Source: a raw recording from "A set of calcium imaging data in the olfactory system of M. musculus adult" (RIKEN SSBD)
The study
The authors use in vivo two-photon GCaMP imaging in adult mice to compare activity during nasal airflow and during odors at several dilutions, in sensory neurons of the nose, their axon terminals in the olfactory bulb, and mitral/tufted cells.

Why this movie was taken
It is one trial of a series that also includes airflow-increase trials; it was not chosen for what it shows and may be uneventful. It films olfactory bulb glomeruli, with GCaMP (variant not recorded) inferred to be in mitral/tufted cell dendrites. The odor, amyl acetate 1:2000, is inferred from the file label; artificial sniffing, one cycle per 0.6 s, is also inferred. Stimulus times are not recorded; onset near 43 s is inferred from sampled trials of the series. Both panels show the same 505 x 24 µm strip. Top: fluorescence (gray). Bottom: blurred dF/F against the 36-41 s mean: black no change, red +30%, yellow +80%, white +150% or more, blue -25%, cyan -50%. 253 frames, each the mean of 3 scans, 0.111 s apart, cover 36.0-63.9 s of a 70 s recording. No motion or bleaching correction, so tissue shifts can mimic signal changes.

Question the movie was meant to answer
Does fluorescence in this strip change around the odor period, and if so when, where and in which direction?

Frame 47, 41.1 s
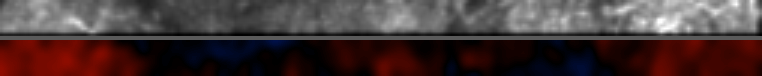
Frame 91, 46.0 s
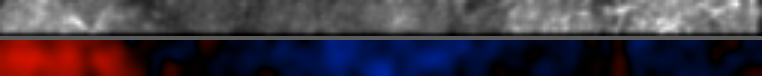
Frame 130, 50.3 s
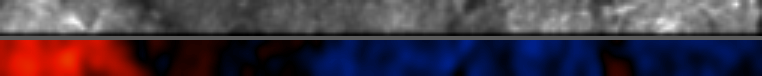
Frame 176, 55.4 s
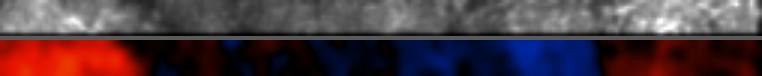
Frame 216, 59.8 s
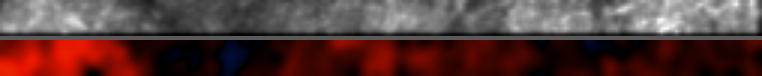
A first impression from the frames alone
One glomerular region is suppressed, then driven up sniff by sniff, then surges when the stimulus apparently ends. Seen: the kymograph shows rises skipped or stunted from about 43.3 to 44.7 s, then sniff-locked peaks that grow over several seconds, then the largest peaks of the trial at about 55.5-57 s, followed by decline. The biggest peak is not the first after the step but about the second, near 56.1 s, so the surge builds across sniffs. Inference: early inhibition or reduced sensory input gives way to excitation; on withdrawal the slower opposing process is unmasked, or excitation outlasts inhibition. Two opposing inputs with different time constants (odor-blocked airflow drive, odor excitation, periglomerular inhibition) could produce all three phases. A brief airflow change at each valve switch is the main rival.

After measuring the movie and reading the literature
One smell unit pauses, climbs, then overshoots
In one recording from one mouse's smell centre, one signalling unit missed a sniff response when the odor apparently arrived, grew brighter over about 12 seconds, and gave its strongest sniff response on the first sniff after the odor apparently ended.

The decisive tests could not be run: no blank-valve trial, varied odor duration, recorded flow or sensory-input imaging is available. What follows is one glomerular region in one odor trial; its cause is untested.

The strip crosses several glomerular regions of a mouse olfactory bulb. The signal, inferred to come from mitral/tufted dendrites, follows a 0.600 s sniff cycle. The reader's three phases are real in the left region, 1 of 5 examined. Each baseline sniff raised fluorescence by 0.331 (SD 0.024). At 43.3 s one response was missing (0.01), the next small (0.21), the third normal (0.33). The trace then climbed for about ten seconds, mainly by a rising floor. At 55.3 s one sniff produced a rise of 0.65, against 0.41 (SD 0.016) before it. Motion, clipping, repeated frames and three-scan averaging do not produce this.

Two details change. The surge does not build: with decay corrected, drive is 1.54 on the first sniff, then 1.25, 1.17 and 1.03, against a plateau of 0.99. And the dip does not show active inhibition below rest; it fits passive decay towards the floor reached in the airflow trial.

The rest of the strip suggests the timing that the record lacks. The right region keeps most of its sniff amplitude while its rhythm moves about 60 ms earlier at 43.3 s and back at 55.4 s. Region M loses sniff modulation in that period and regains it as the left region surges.

Against a local explanation, C, the second such region, recovers about 1.2 s later, and all four other regions dip slightly at onset and rise after offset. Some of the effect may be strip-wide.

In the airflow-increase trial of the same tissue, M, C and R rise and the left region is silenced without a surge. A puff of extra air should therefore have excited M and C here; they fell.

I favour opposing processes, fast suppression and slower, longer-lasting excitation, at about 0.45. Chief rivals are odor concentration falling through a preferred range, and valve airflow changes.

Each ingredient is known: offset and rebound responses in mitral/tufted glomeruli (PMC13066794), the nearest paper opened; facilitating and biphasic responses (PMC8059884); decrement responses (PMC6397952). What is left as new is the combination in one glomerulus, sniff by sniff, among passages read. The probable source paper, Iwata et al. 2017 (cited), could not be opened and may show this.

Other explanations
1. Odor concentration dynamics with a non-monotonic glomerulus (about 0.25). Falling concentration after valve closure passes a preferred range. For: the extra drive fades over two to three sniffs. Against: the first sniff is the largest; and rising concentration at onset should also give a surge, but there is a dip. Not excluded without concentration measurement.

2. Brief airflow change at each valve switch (about 0.17). For: a small change in all five regions at onset. Against a brief increase: the airflow-increase trial excites M, C and R and silences L, but here M and C fall. Against an interruption: R keeps most of its amplitude. A brief decrease at offset could raise L, but L recovered slowly when the airflow increase ended.

3. Sustained airflow decrease rather than odor (about 0.08). For: M and C down with L up is the reverse of the airflow trial. Against: R amplitude does not fall in the plateau (0.11-0.12), and L dips first.

4. Receptor-level inhibition then excitation in the sensory neurons: included in the main explanation as a possible site; not separable here.

5. Motion, focus, bleaching, sampling or display artefact (about 0.03). Against: checks.

6. Change of sniff rate at onset or offset (about 0.02). Against: 1.66-1.67 Hz in all three periods.

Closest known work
Nearest opened: PMC13066794 (passages read). Mouse mitral/tufted glomeruli, Thy1-GCaMP6f. Same: OFF responses, rebound excitation after suppression, activity outlasting the odor. Differs: emphasis on mostly separate ON and OFF groups. Left as new: dip, climb and offset surge in one glomerulus resolved sniff by sniff, in one trial, not described in the passages read.

PMC8059884 (passages read). Glutamate and calcium in mitral/tufted glomeruli. Same: slow facilitating rises, suppressive responses, and biphasic responses in 26 of 748 glomerulus-odor pairs. Differs: 2-4 s odors; no offset surge in the passages read.

PMC6397952 (passages read). Mitral/tufted spikes that signal concentration increments or decrements within a sniff. Differs: spikes, concentration steps.

PMC3578271 (passages read). OFF calcium responses to isoamyl acetate in juxtaglomerular cells that follow changed duration. Differs: interneurons; ON and OFF shown in different cells.

PMC3610170 (passages read). Offset responses in awake mice can come from sniff bursts; here the rhythm is fixed.

PMC6597857 (passages read): artificial inhalation and suppression. PMC12506969: airflow background. PMC5719977: no useful offset passage. PMC3727441 (biphasic inhibition-excitation in external tufted cells, cited) and PMC6596515 could not be opened.

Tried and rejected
Surge building sniff by sniff: rejected; the first sniff has the largest drive in all 12 settings. Extra drive confined to the first sniff (my earlier wording): rejected by a check and already doubtful from a check. The a check drive estimate alternated between cycles because 0.6 s is not a whole number of frames; a check replaces it.

Sampling and averaging: each frame averages three scans (0.111 s, 5.4 frames per sniff). Resampling the plateau waveform with noise and a phase jump of up to 60 ms gave a largest rise of 0.50 in 2,000 runs, against 0.65 seen. It cannot produce the surge. Averaging does limit timing to about 0.1 s. The excerpt 36.0-63.9 s hides whether L ever returns to baseline.

Dip pushed below the resting floor: not supported; it decays towards the airflow-trial floor.

Larger sniff amplitude as the main cause of the climb: rejected; troughs go from -0.16 to +0.14 while the rise goes from 0.33 to 0.41.

Motion: a 3 px simulated shift gives at most 4%.

Light shared with the gap: subtracting the gap leaves the missing response (0.11 against 0.87) and the surge (1.53 against 1.02). A small strip-wide component remains.

